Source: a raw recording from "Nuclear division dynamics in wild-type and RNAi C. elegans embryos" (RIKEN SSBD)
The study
A collection of 3D time-lapse DIC recordings of early C. elegans embryos, either wild type (N2) or with one gene silenced by RNAi, made to measure nuclear division dynamics. Among the movies listed with this one are two more gop-2 RNAi embryos and four wild-type embryos.

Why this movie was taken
It is one recording of many, not chosen for what it shows, and may be uneventful. It films one embryo after RNAi of gop-2 (C34E10.2). Imaging is label-free DIC: there is no fluorescent marker, and grey levels reflect optical relief, not the amount of any molecule. The six panels (three across, two down) are six focal planes of the same embryo, 3.5 µm apart, in reading order, so a nucleus can pass from one panel to the next. Scale 0.158 µm per pixel. There are 180 frames, 40 s apart, from 0 to 119.3 min; time since fertilisation is not recorded and anterior is not marked. Each frame was shrunk and divided by its median brightness, so overall brightness changes cannot be interpreted. 78 frames are missing and appear black; these are gaps in the copy, not events.

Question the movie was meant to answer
When and where do nuclei divide in an early embryo after gop-2 RNAi, and does this differ from wild type?

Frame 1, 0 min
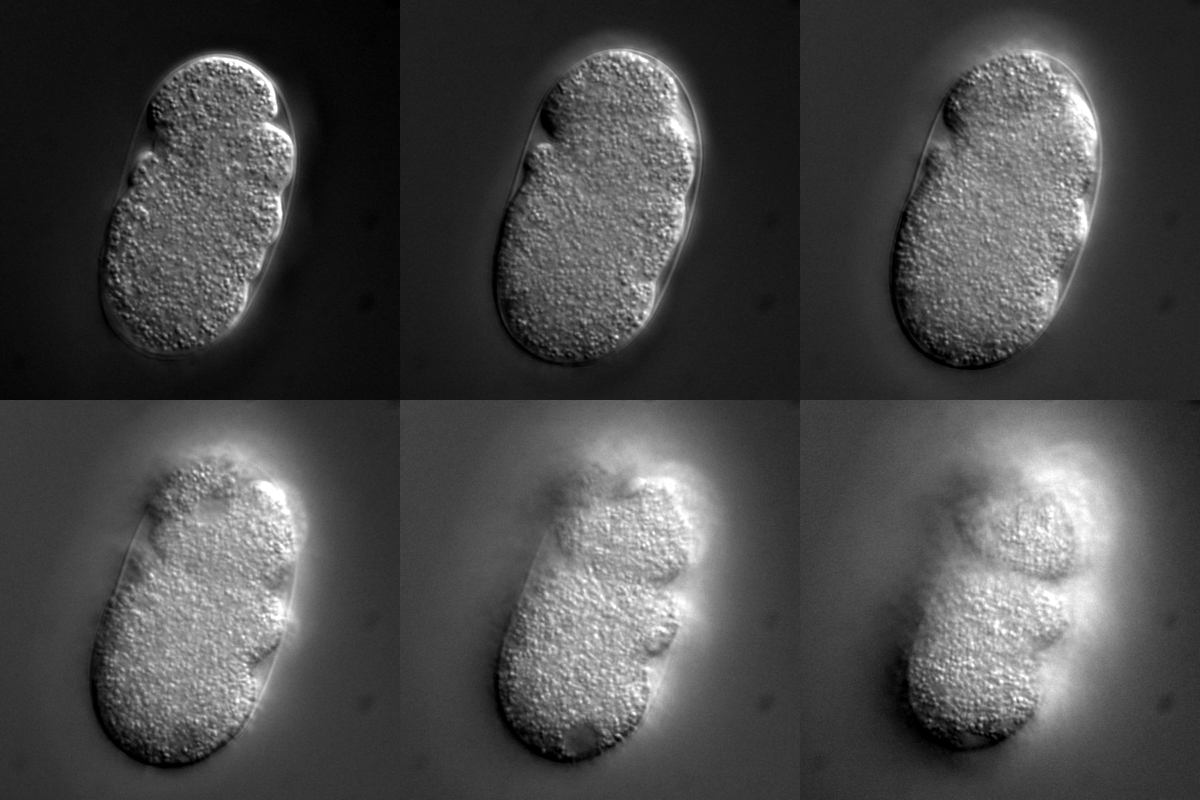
This is a one-cell *C. elegans* embryo inside its eggshell. DIC contrast comes mainly from yolk and lipid granules, so nuclei, which exclude them, appear as smooth clearings. Normally the sperm's centrosomes mark the future posterior. Cortical actomyosin flows away from that end, carrying anterior PAR proteins with it, while PAR-2 and PAR-1 occupy the posterior cortex. The contracting anterior cortex ruffles and may form a transient pseudocleavage furrow. The pronuclei then meet, and a posteriorly displaced spindle divides the zygote into a larger AB and a smaller P1, which divide asynchronously. The experiment asks whether depleting gop-2, a gene of the gro-1 operon, alters the timing or positions of these nuclear divisions.

The zygote is now polarising, before its first mitosis. Its cortex is strongly contractile: deep indentations cut into the upper part and flank, but the cytoplasm stays continuous through the middle planes, so these are ruffles or pseudocleavage, not completed cytokinesis. The lower pole is smooth and holds a small clearing against the cortex in the fifth plane, probably the sperm pronucleus, which would make that end posterior. A fainter clearing near the opposite pole in the fourth plane may be the oocyte pronucleus. Nothing here yet indicates an RNAi defect, as wild-type zygotes also ruffle.

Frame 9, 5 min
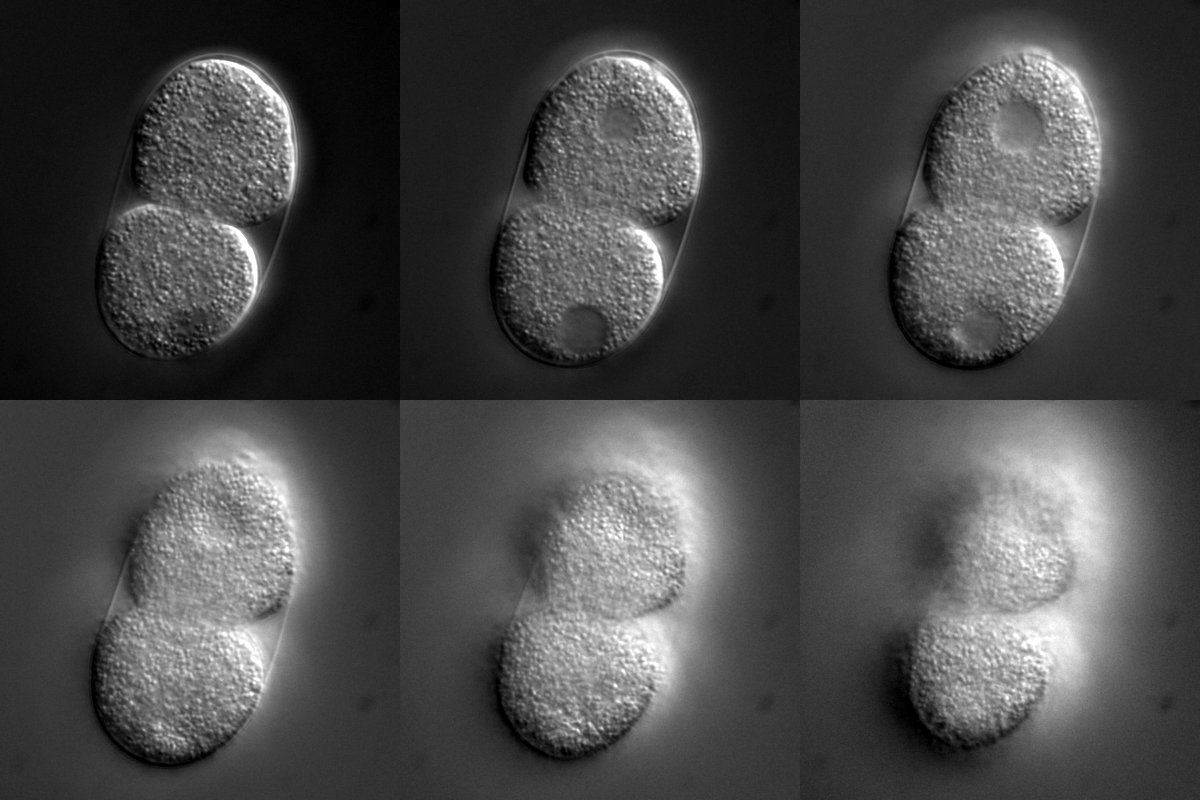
The zygote has gathered its scattered contractions into one deep pseudocleavage furrow, and its two pronuclei have grown. The earlier ruffles have smoothed out, leaving a single waist around the middle, probably where the contractile anterior actomyosin cap meets the relaxed posterior cortex. This is very unlikely to be the two-cell stage. Granular cytoplasm still runs through the waist in the second and third planes with no clear membrane across it, and five minutes is too short for pronuclear meeting, mitosis and cytokinesis.

The presumed oocyte pronucleus is now a distinct round clearing, further in from the upper pole. The presumed sperm pronucleus has enlarged to a similar size, consistent with nuclear import and chromatin decondensation, and still lies near the opposite cortex. Both are now clearest in the second and third planes, so they have also shifted in depth. This strengthens the reading of the lower end as posterior. The pronuclei have not yet met, and no gop-2 defect is evident.

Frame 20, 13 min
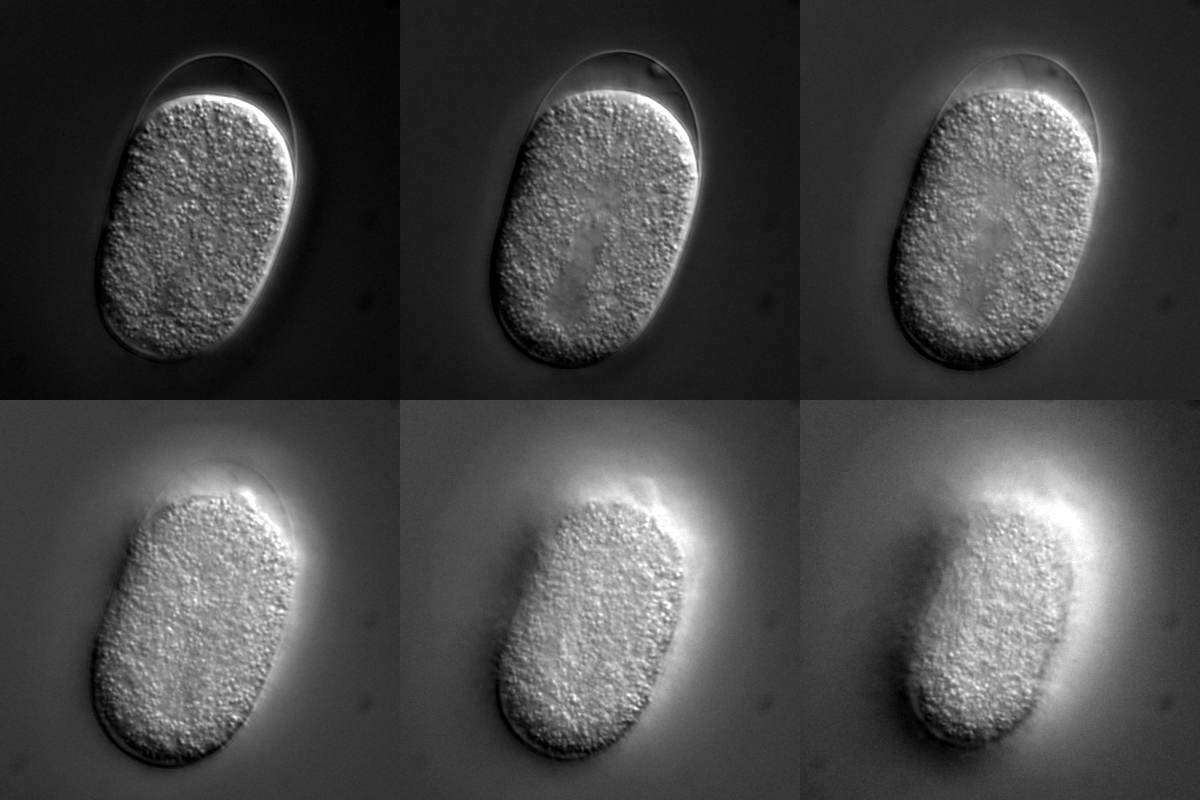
The zygote has entered its first mitosis: both pronuclei are gone as round clearings, replaced by an elongated granule-poor spindle region along the long axis in the second and third planes. Its two broad ends are probably the centrosomes, whose astral microtubules exclude yolk granules and draw nearby ones into the radial rows seen around them. The long shape fits late metaphase or early anaphase, but chromosomes are not resolved. Pronuclear meeting, centration and envelope breakdown must have occurred in the unseen minutes.

The spindle's lower end lies closer to its pole than the upper end does, as expected if PAR-dependent cortical dynein pulls harder from the posterior. This supports the earlier polarity reading.

The pseudocleavage furrow has relaxed completely, confirming it was not cytokinesis, and no cleavage furrow has started. The zygote has also drawn back from the presumed anterior shell, where a small body may be a polar body. Spindle assembly and alignment show no obvious gop-2 defect.

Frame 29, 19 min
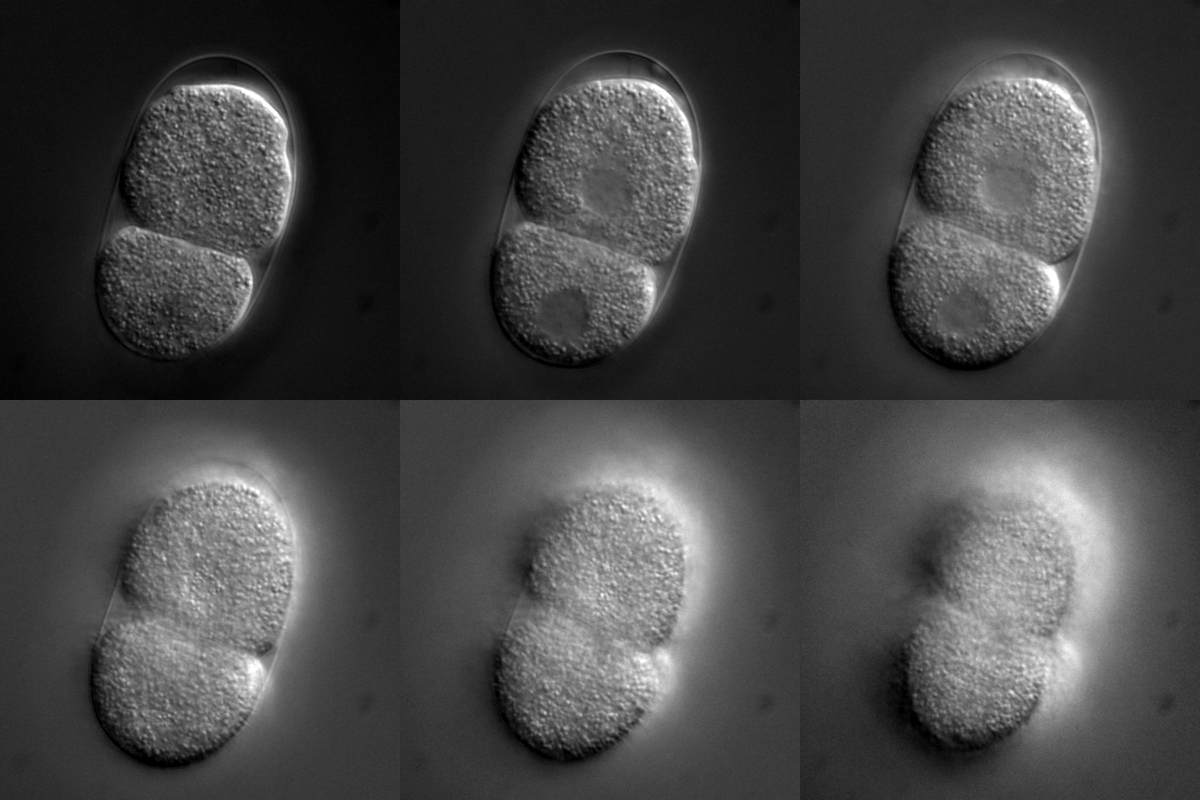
The zygote has completed its first mitosis and an unequal cytokinesis, giving a larger AB above and a smaller P1 below. The furrow was already cutting in from both sides by 14 min, barely more than a minute after the spindle stage, and the boundary was then continuous in the deeper planes but still open in the shallow ones. By 19 min it crosses the embryo in the upper planes too, so the contractile ring has closed where the spindle midzone specified it. The off-centre cleavage plane fits the posterior spindle displacement seen earlier and supports the lower end as posterior.

Each daughter has one round granule-poor clearing in the second and third planes, so the chromosomes have probably segregated into two re-formed interphase nuclei. The P1 nucleus lies well away from the new boundary, while the AB nucleus is nearer its cell's centre. The AB cortex is indented on one flank, probably from residual actomyosin contraction, and the cell has spread into part of the anterior gap.

Furrowing so soon after the spindle stage suggests anaphase was beginning at 13 min. Division geometry shows no obvious gop-2 defect; the delay between AB and P1 divisions is the next test.

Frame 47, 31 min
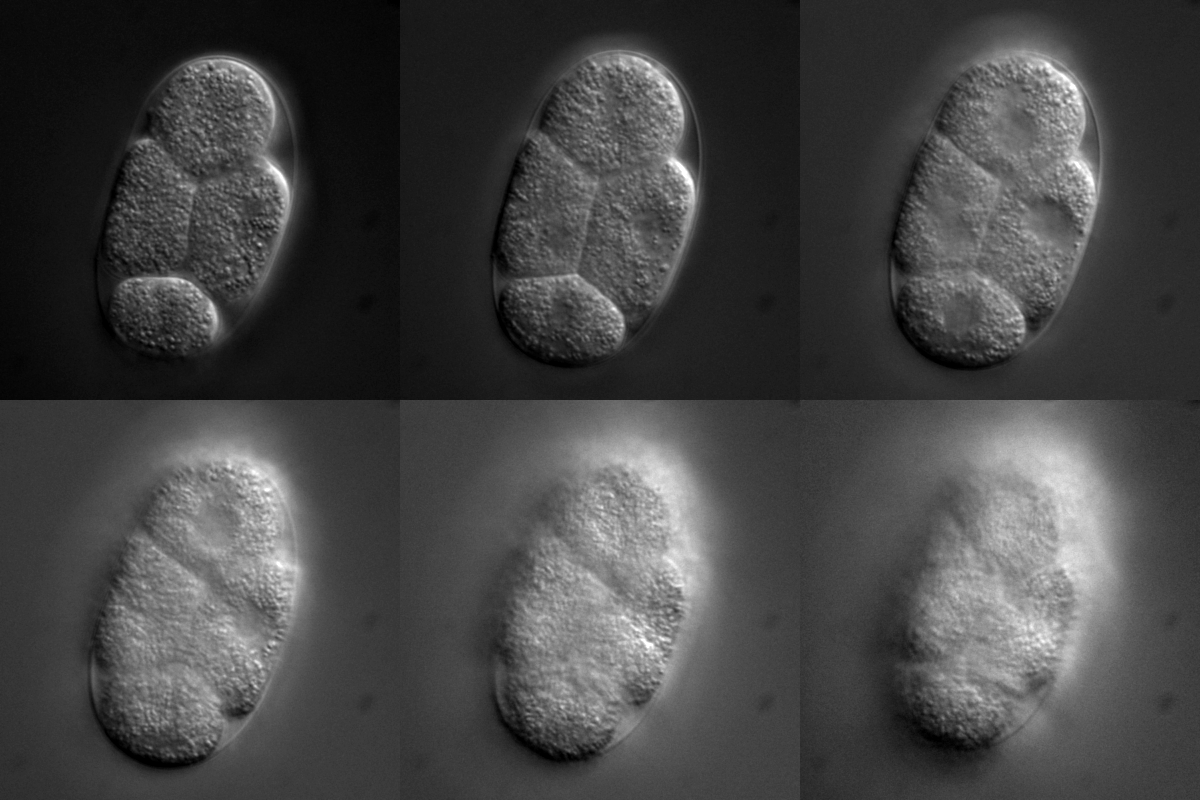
Both daughters have completed another round of mitosis and cytokinesis, giving a four-cell embryo. ABa occupies the anterior end and the small P2 the posterior end, with ABp and EMS side by side between them. The middle planes show the new boundaries, and each cell has a granule-poor clearing, most readable in the third and fourth planes, consistent with one nucleus per cell. The clearing in the middle cell on the embryo's indented flank is less certain.

P2 is clearly the smallest cell, so P1 probably also divided unequally, which supports the polarity reading. In wild type, AB's spindle forms across the long axis and P1's rotates onto it; the confining shell then skews the daughters into a rhombus like this one. I cannot securely tell ABp from EMS here.

At 23 min AB and P1 were both still undivided with large nuclei, so both divisions fell in the next seven to eight minutes. That is too coarse to measure the AB–P1 delay. The arrangement shows no obvious gop-2 defect.

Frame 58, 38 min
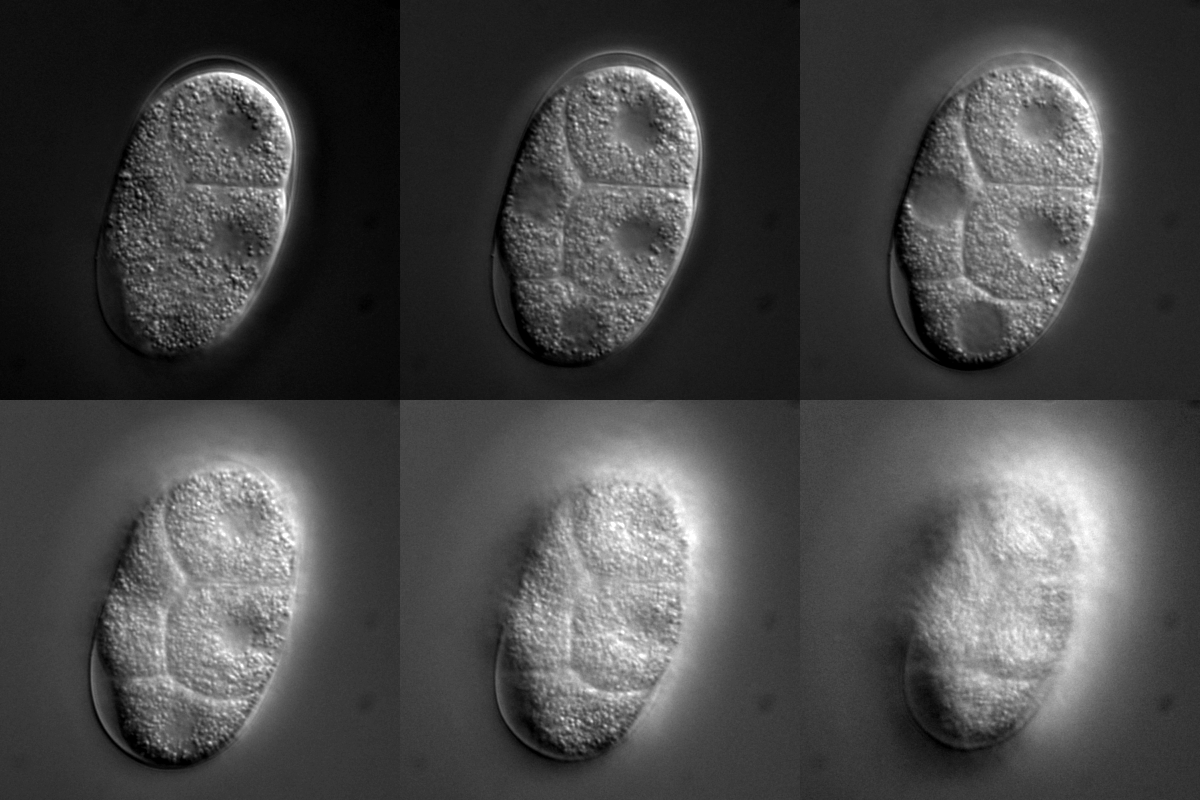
The embryo has stayed at four cells while its contacts tightened, and the two AB daughters now appear to lead P1's daughters in the cell cycle. ABa and the neighbouring middle cell share similar fuzzy-edged clearings, while P2 and the other middle cell have round, sharply bounded nuclei that have grown and cleared, as expected in interphase. This pairing identifies the cell on the formerly indented flank as ABp and its partner as EMS, which I could not tell apart before.

The fuzzy clearings span at least four planes, so ABa and ABp may be in late prophase or early mitosis, with spindles seen nearly end-on, but chromosomes and spindle poles are not resolved. Neither has begun a furrow.

The boundaries have broadened: EMS now stretches along ABa's flank, and P2 abuts both ABp and EMS. In wild type, P2 uses these contacts to signal through Notch to ABp and Wnt to EMS. The AB-first order looks normal, with no clear gop-2 defect.

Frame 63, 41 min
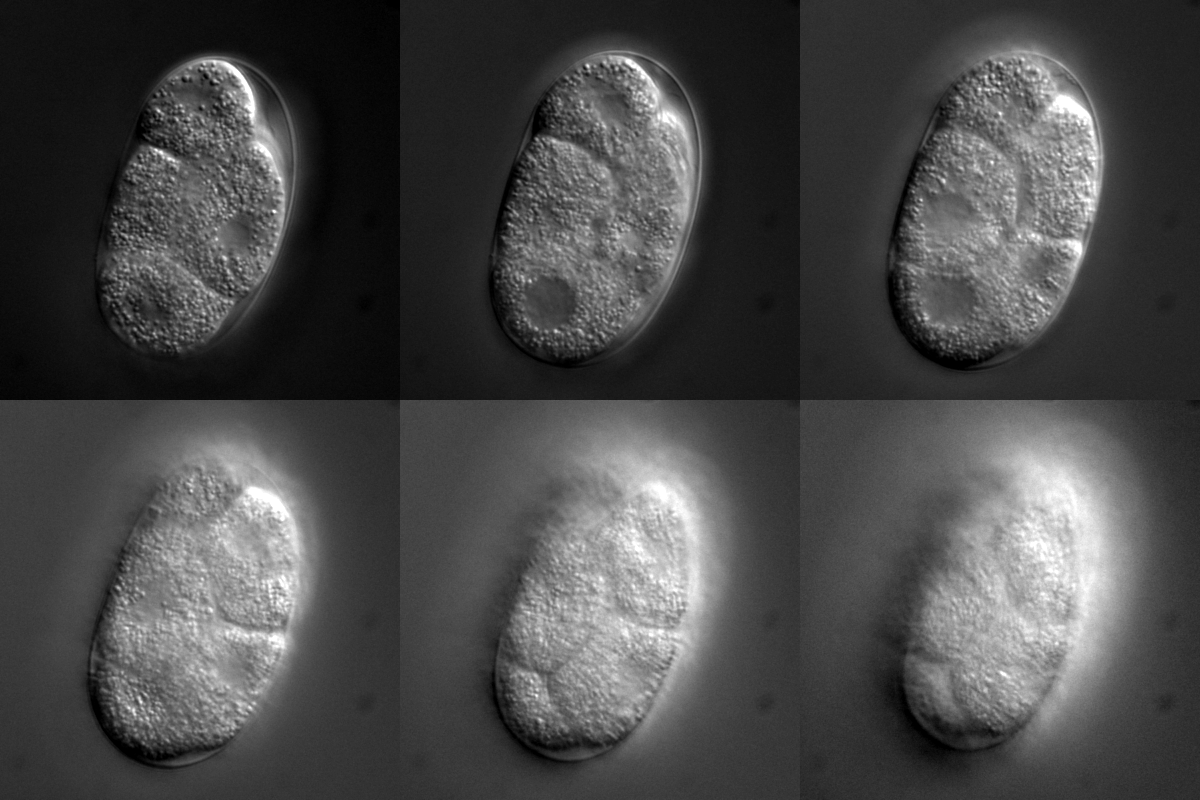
ABa and ABp have both divided within these three minutes, giving a six-cell embryo and confirming the AB-first order. Each has left one daughter in the shallow planes and the other in the deeper ones, so both spindles lay largely along the depth axis, as the end-on reading suggested. A cleft now separates the anterior cell from a sister that reaches further posteriorly and deeper, and some daughters already show small granule-poor clearings, probably re-forming nuclei.

The shallower sister of each pair lies more anteriorly. In wild type, chiral cortical flows skew these divisions so that the left daughters move forward, but handedness cannot be verified here.

EMS has become broad and domed, and its round nucleus has given way to a wide, fuzzy clearing in the third plane, probably early mitosis; no furrow is visible. P2 keeps a large, sharply bounded nucleus, so it lags. P2 has also shifted toward the EMS side as an ABp daughter spread posteriorly. The sequence shows no obvious gop-2 defect.

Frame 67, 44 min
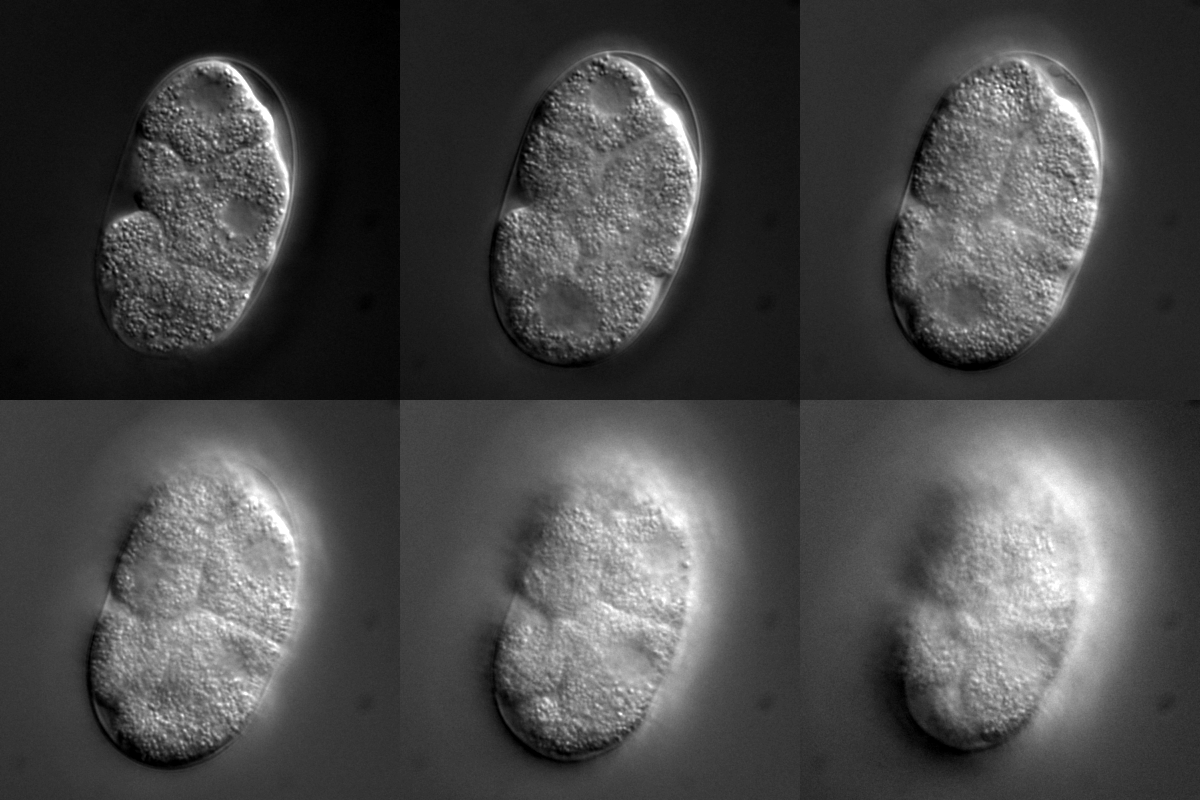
EMS is now dividing, right on schedule after the AB pair, taking the embryo to the seven-cell stage, or to its last moments before it. At 43 min EMS was still undivided with a diffuse mitotic clearing; within about a minute a deep cleft has cut in from its free flank through most planes. A boundary crosses much of the embryo in the fourth and fifth planes, so cytokinesis is well advanced, though closure is not certain.

The furrow separates an anterior daughter, presumably MS, from a posterior one beside P2, presumably E. In wild type, Wnt and Src signalling from P2 aligns this spindle along the long axis, and Wnt signalling lowers nuclear POP-1 in E, giving gut rather than MS fate; the geometry here fits.

P2's nucleus has lost its crisp rim and moved inward, probably because its envelope is breaking down or already has. The AB daughters' nuclei are round and larger, as expected in interphase. The AB–EMS–P2 order remains normal, with no evident gop-2 defect.

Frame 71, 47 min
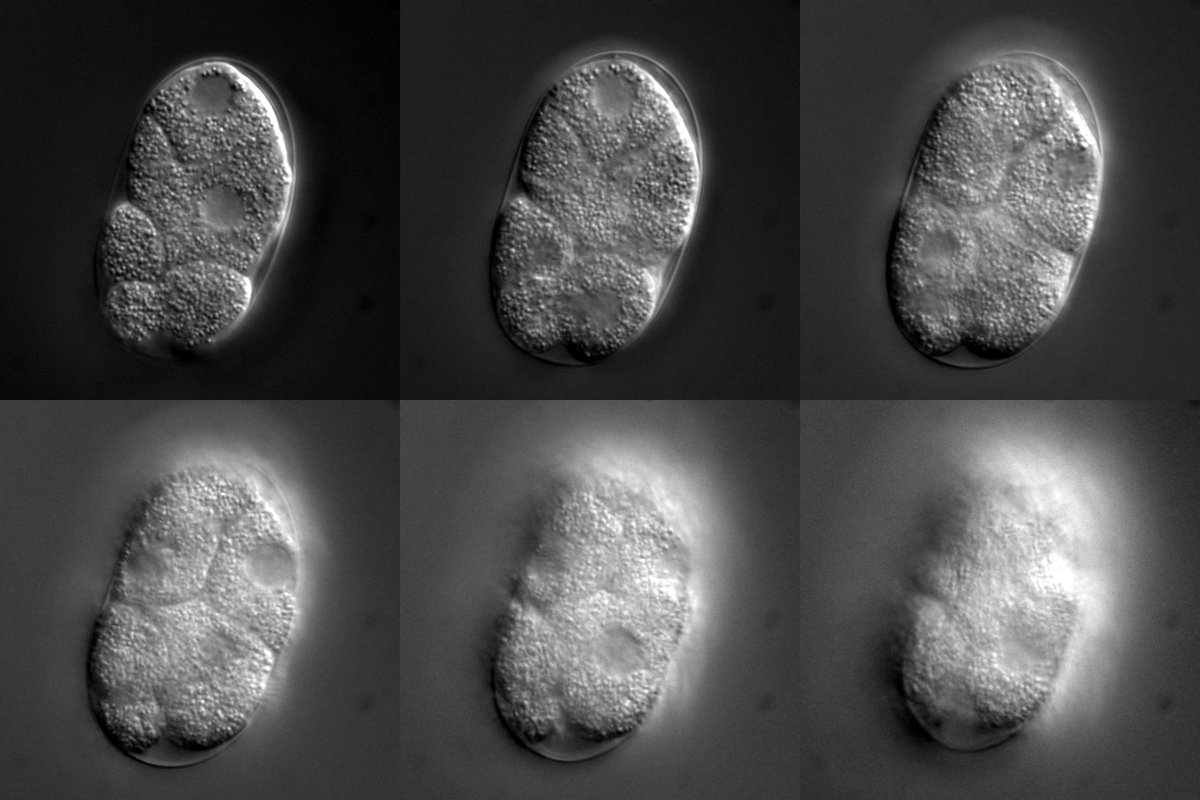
P2 has now divided, bringing the embryo to the eight-cell stage and completing the AB–EMS–P2 order. A new cleft at the posterior pole runs through most planes and separates a larger daughter, presumably C, from a smaller one beside E, presumably P3. Closure is not certain in every plane.

P3's place beside E fits wild type, where MES-1/SRC-1 signalling at the EMS contact helps reverse P2's PAR polarity, keeping the germline daughter next to the gut precursor. C still has a diffuse clearing, consistent with a nucleus re-forming.

EMS cytokinesis has also finished: MS and E are separated by a boundary, and each has a round nucleus. The four AB daughters' nuclei have grown large and sharp-edged, as expected in interphase. Order and unequal P2 division show no obvious gop-2 defect.

